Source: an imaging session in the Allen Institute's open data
# Each picture sets a standing level of inhibitory activity in one mouse's visual cortex

In this mouse, the inhibitory neurons of primary visual cortex swell and subside together over many seconds. Such waves are usually put down to running or arousal. Here the best predictor was which photograph was being flashed on the screen. Each picture held the population at its own level, through the blank intervals as well as the flashes, and the differences between these levels dwarfed the calcium response to any one repeated flash.

The picture that held the cells highest was, once it was repeating, among the weakest at driving them flash by flash, and a plain grey screen raised them about as much. The likeliest reading is that these familiar pictures hold most of the interneurons down, and that their apparent favourite is the picture that holds them down least.

## The cells and the task

Cortical inhibition comes from several families of neurons. Parvalbumin (PV) cells inhibit the cell bodies of excitatory neurons, and somatostatin (SST) cells inhibit their dendrites. Cells containing vasoactive intestinal peptide (VIP) mainly inhibit SST cells, which inhibit them in return. Further families, called Lamp5 and Sncg, are common near the surface. Because interneurons inhibit one another, a stimulus can lower their activity as well as raise it.

The mouse, a four-month-old female, made the calcium indicator jGCaMP8s in inhibitory neurons of all families, so the family of any one cell is unknown. A two-photon microscope followed 548 cell bodies about nine times a second, in eight planes from 48 to 318 µm deep, spanning layer 1 to roughly the bottom of layer 2/3. Activity is given as percentage change in fluorescence (ΔF/F), and differences as percentage points. Calcium outlasts the spikes that admit it, so firing can only be inferred, by allowing for each cell's slow decay.

The mouse was at a late stage of training in change detection. One of eight familiar photographs flashed for 250 ms every 750 ms, typically for about nine seconds, until another replaced it. A prompt lick after the change earned water. The hour-long task had five minutes of grey screen on either side and was followed by a short film shown ten times. The mouse ran for 88% of the task. It worked for 33 minutes and then all but quit licking, so the same cells can be compared with and without the reports and rewards.

The pictures are lettered A to H here, in order of the activity they sustained. A is the Allen Institute's image 62 and C is its image 77.

## The picture sets the level

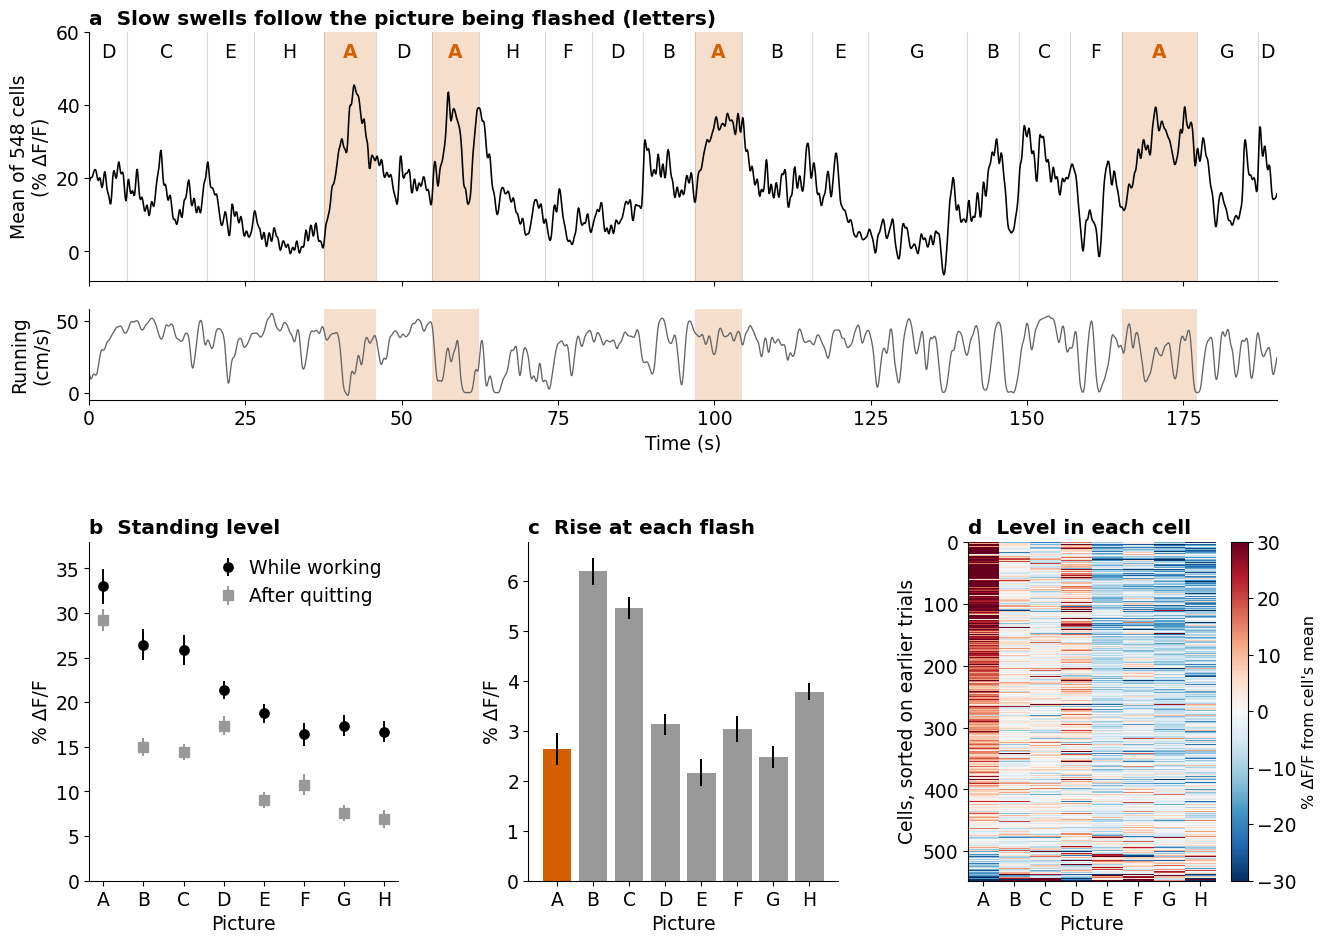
The top of the figure shows three minutes of population activity after the mouse had quit. Each run of picture A brings a swell. A picture's standing level is the mean activity over flash and gap together, from the sixth flash onward and away from licks. It was 31% under A, about 20% under B, C and D, and 12 to 14% under the other four. That range of 19 points compares with a rise of only 2 to 6 points at each flash, partly because calcium accumulates across flashes.

Standing level depended on the picture in 534 of the 548 cells, and 335 cells (61%) stood highest under A. The flashes gave a different ranking. Picture B evoked the largest rise, 6.2 points, against 2.6 for A, and fewer than 30 cells gave their largest rise to A. The favourite picture of these interneurons therefore depends on whether one asks about their level or their steps.

Running does not explain the levels. Mean speed was 46 cm/s under A and 45 cm/s under the rest, and A's lead held from near standstill to a sprint. On held-out stretches, the picture alone predicted 34% of the variance in standing level, time in the session 21%, and running 12%, in a mouse that rarely stood still. The surrounding mesh of inhibitory fibres also brightened under A, but its stray light is not the cause: with that background heavily subtracted, A still came first in 47% of cells, far ahead of any other picture.

Pupil size and gaze were not available. A picture-specific change in either could be part of the route from picture to cells.

## Most cells seem to be held down by pictures, while a few are driven

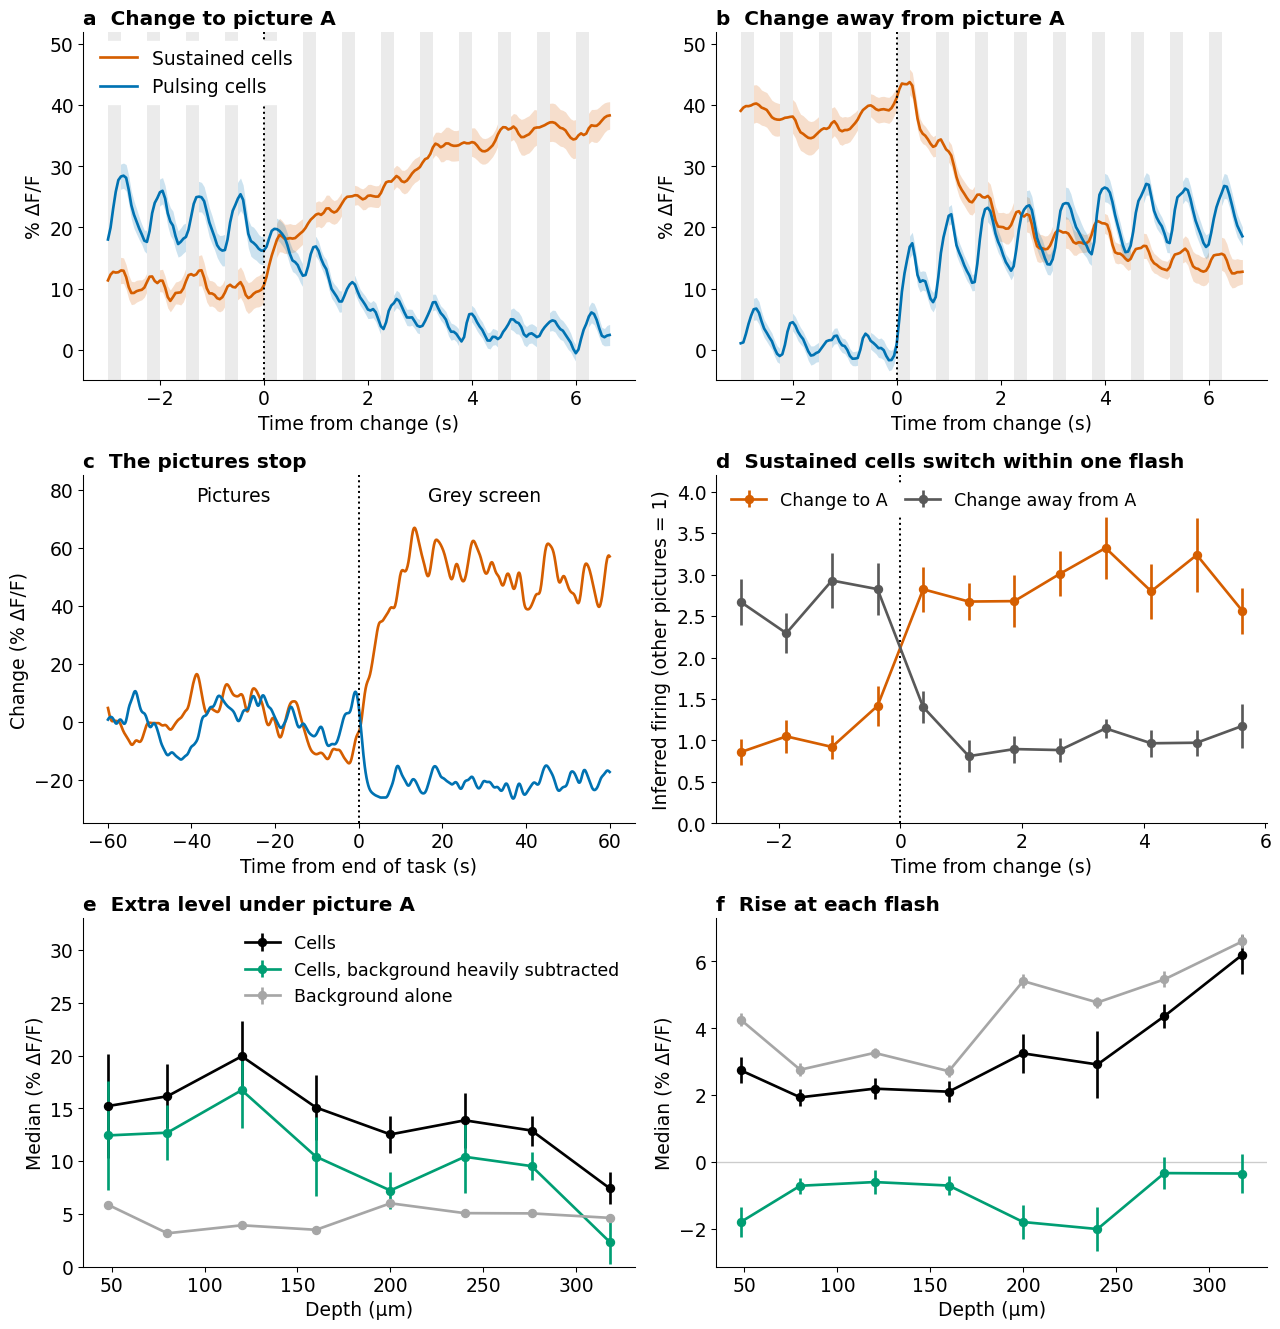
Picture A clearly raised 384 cells (70%) and clearly lowered 46 (8%). These are the two sides of a continuum, but they behave differently enough to deserve names. The majority, the sustained cells, stood at 37% under A and 9 to 20% under other pictures, and rose only 2.8 points with each flash. The minority, the pulsing cells, rose 8.0 points per flash. They stood at 13 to 30% under the other pictures and sank to 4% under A. Panels a and b show the groups trading places at changes that drew no lick, with flashes as grey stripes.

The pulses are the minority's own: their inferred firing more than doubled during flashes. The sustained cells' small rise is largely stray light from the fibres, and vanished when the background was heavily subtracted. Their inferred firing was two to three times as high under A as under other pictures, in flash and gap alike.

The grey screen suggests why. When the task ended (panel c), 98% of sustained cells rose, by 50 points on average, while the pulsing cells fell by 21. Running hardly changed, from 38 to 36 cm/s. The reverse had happened when the task began, although the mouse then also slowed and started to drink: sustained cells fell by 32 points and pulsing cells rose by 33. Each transition occurred only once, but both steps in the sustained cells exceeded any from one minute to the next within the task. By the fifth minute of grey, the sustained cells had settled within about 3 points of where picture A had held them. For both groups, repeated A resembled an empty screen.

Other work offers a mechanism. In this task, familiar pictures suppress VIP cells (Garrett et al., 2020). VIP cells favour low contrast and SST cells high contrast (Millman et al., 2020). Gratings excite PV and SST cells, inhibit Sncg cells, and have mixed effects on VIP and Lamp5 cells (Bugeon et al., 2022). My guess is that A offers little contrast to this patch of cortex, so that it barely recruits the SST-like pulsing cells, and the sustained cells escape their inhibition. The pictures themselves were not available to check this. A is not simply a blank, for its first flash after a change raised the population by 11 points, about as much as any picture. The sustained cells are also too numerous to be VIP cells alone.

The groups are not locked in a see-saw. Across the other seven pictures their levels tended to be opposed, though seven are too few to be sure (correlation −0.53). But the film raised both groups above the preceding grey, with similar time courses (0.85, or 0.49 with the background heavily subtracted). Visual input as such does not suppress the sustained cells; these repeated stills apparently do, and whether their familiarity matters was not tested. A general withdrawal of excitation during repetition would explain that as well as direct inhibition would.

## Calcium lingers, but firing seems to switch within one flash

The standing level took seconds to form. After a change to A, the sustained cells covered half the distance to their new level by the third flash and over 90% by the seventh, about five seconds in. They were still raised beyond the sixteenth flash. Median time constants were 2.5 s for sustained cells and about 1.5 s for pulsing cells. The level faded slowly too. After A had gone, it left the sustained cells 10 points higher at the third flash of the next picture and 3.5 points higher at the seventh.

As a result, the population's calcium held two pictures at once. During the first flash of a new picture, after the mouse had quit, the pattern of levels across cells still identified the old picture on 88% of held-out changes. The pattern of rises during that same flash identified the new picture on 92%. Chance is one in eight.

This lag probably reflects slow clearance of calcium rather than a memory in the circuit. On the grey screen before any picture had appeared, spontaneous fluctuations in the 122 cleanest sustained cells faded about as slowly, in 2.1 s. Cells that were slow then were also slow to follow picture A (rank correlation 0.55). The sustained cells' inferred firing reached its new rate within the first flash cycle of A, and was back down by the second flash after A had gone (panel d above). During the first flash of a new picture, the pattern of inferred firing identified that picture on 96% of changes and the old one on 1%.

The lingering level also had no evident effect on behaviour. The mouse caught 15 of 18 changes away from A (83%) and 76% of the others, with nearly the same reaction time. The recent past did show in the size of the response. Changes evoked 9.3 points against 4.0 for repeats while the mouse worked, as expected if the inputs carrying the old picture had adapted.

## Shallow cells hold levels and deeper tissue follows flashes

The balance between the two signals shifted with depth (panels e and f above). In the three planes from 48 to 120 µm, the median cell stood 18 points higher under A than under other pictures, and rose 1.9 points per flash. In the two planes at 276 and 318 µm, the figures were 10 and 5.1. Cells rising more than 5 points per flash made up 20% of the shallow population and 54% of the deep one.

The gradient in standing level belongs to the cell bodies, mostly the bright ones. It survived heavy subtraction of the background, at 14 points against 6. The gradient in flash responses may belong partly or wholly to the fibres around them. The background's own flash response grew from 3.3% to 6.2% with depth, and heavy subtraction left only 5% of shallow cells and 8% of deep ones rising more than 5 points. Sideways there was no map: cells less than 50 µm apart were no more alike in their picture preferences than cells over 200 µm apart (correlations of 0.34 and 0.33).

The probable cause is the known layering of the families. Lamp5 and VIP cells are concentrated near the surface, while PV and SST cells become commoner below, closer to the incoming visual drive. The median time constant also shortened, from about 3 s in the top plane to 1.5 s in the bottom one. Spontaneous calcium faded faster at depth too, so this may reflect how the families handle calcium rather than how long they inhibit.

## Drinking briefly quiets most of the population

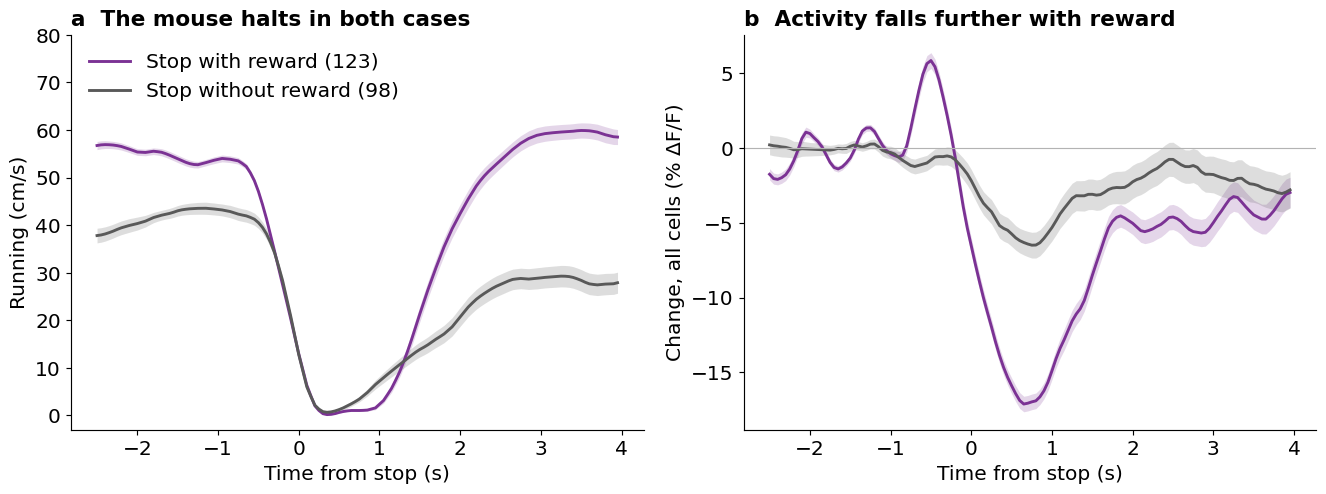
After a correct lick, the mouse halted to drink, and mean activity fell from 24% before the change to 7% about a second after the water arrived. Of 548 cells, 499 fell reliably and two rose. Sustained cells fell by 18 points and pulsing cells by 10. The next flash left almost no bump in the average trace. The pulsing cells answered the second, and the whole population's response was back by the third, as the mouse set off again.

Stopping accounts for only part of this. Activity dropped 16 points in 123 rewarded stops and 6 points in 98 unrewarded ones. Rewarded stops began from faster running and came earlier in the session, but a difference of 12 points remained after allowing for speed, period and starting level. The 21 unrewarded stops made while the mouse was still working produced a drop of only 4.

Some of the dip may be optical or come from the fibres. The background also dimmed by 10%, and subtracting it heavily left 288 cells falling and 80 rising, although the brightest cells still fell by 15 points. Nor did the dip wipe out the trace of picture A: about half of it remained 1.5 s after a change, whether or not the mouse drank. That fits a trace held in slowly clearing calcium.

The direction is unexpected. Early in the learning of an auditory task, reward activates most VIP cells across the cortex, including visual cortex (Szadai et al., 2022). Here at most one interneuron in seven rose during drinking. A fully expected reward may instead mark a pause in looking, during which the arousal-related drive to visual cortex lapses. That is a guess, because reward, prolonged licking and any narrowing of the eyes cannot be separated here.

## The cortex registers a picture that the mouse ignores

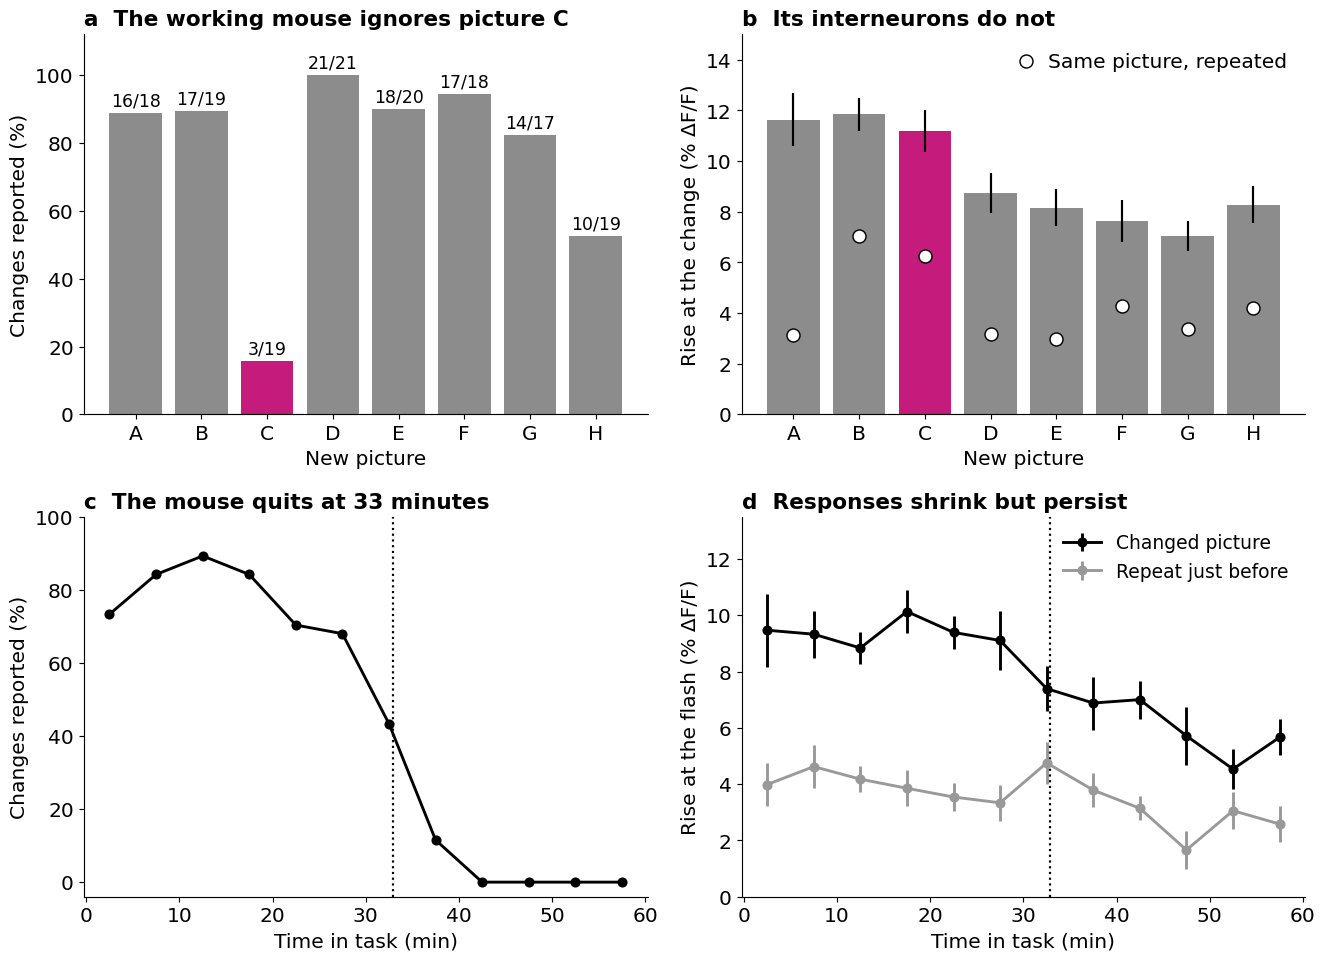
While working, the mouse reported 113 of 132 changes (86%) to seven of the pictures, and licked on only 2 of 23 sham changes. Yet it reported just 3 of 19 changes to picture C. These misses were spread through the working period, and the mouse ran through most of them without braking. The failure was one-sided: it caught 18 of 19 changes away from C. Picture H was a milder case, at 10 of 19.

The interneurons had no such blind spot. The 16 missed changes to C evoked a rise of 11.1 points, against 9.5 for changes the mouse caught and 4.0 for the flash just before. The pattern of rises identified the picture as C on all 16. A population pattern that distinguishes changes from repeats flagged 14 of them, and about 95% of caught changes. Across the eight pictures, the size of the change response showed no relation to the mouse's success (rank correlation −0.12). Repeats of C also evoke large responses, so a change to it stands out less, but the same was true of B and F, which the mouse reported well.

Cortical activity did bear some relation to choice. For a given picture, caught changes evoked about 2 points more than missed ones, although early braking could contribute to that difference.

The identity of C clearly reached this patch of cortex, so the failure probably lies in how later circuits use it. One guess is that the mouse has partly learned which pictures to lick for, in place of a general rule about change, and that C falls outside that set.

## Preferences survive the mouse's quitting

After 33 minutes and about 0.8 ml of water, success fell from 116 of 151 changes to 4 of 159. The mouse kept running, at 33 cm/s compared with 46 before. The response to a change shrank from 9.3 to 5.8 points, and most of that loss remained after allowing for speed. It was still twice the response to a repeat. The decline was gradual (panel d), so fading motivation, an hour of adaptation and slow drift in the imaging cannot be told apart.

The differences between pictures did not fade. Picture A's lead over the rest grew from 13 to 18 points, mainly because the cells stood lower under the other pictures. A cell's profile across the eight pictures correlated at a median of 0.88 between the two periods, against 0.34 for pairs of different cells. Preferences measured from the flash rises were noisier, at about 0.6. All 287 cells that A clearly raised during the working period were raised again afterwards, and 33 of the 35 it lowered were lowered again.

Calcium patterns from the working period identified the picture after quitting on 98% of repeats, using only the last 200 ms of the blank gap. Inferred firing late in the gap did so on 60%. The standing levels therefore need neither licking nor reward. They most likely reflect stable visual inputs, whether built in or learned, with the animal's state shifting the overall amount of activity.

## What this session leaves open

These results come from one column of cortex in one mouse on one day. They show that a large share of slow, shared interneuron activity can be set by what the animal is looking at, even when the stimulus is present only a third of the time. They do not show how much inhibition excitatory neurons received, since those were not recorded and many interneurons inhibit each other.

The proposed mechanism makes two predictions. The pulsing cells should prove to be rich in SST cells, and the sustained cells in VIP, Lamp5 and Sncg cells. And in a patch of cortex that views another part of the screen, a different picture should play the role of A.

## Sources

Garrett et al., 2020, eLife (PMC7043888). Millman et al., 2020, eLife (PMC7591255). Bugeon et al., 2022, Nature (PMC9279161). Szadai et al., 2022, eLife (PMC9683790).

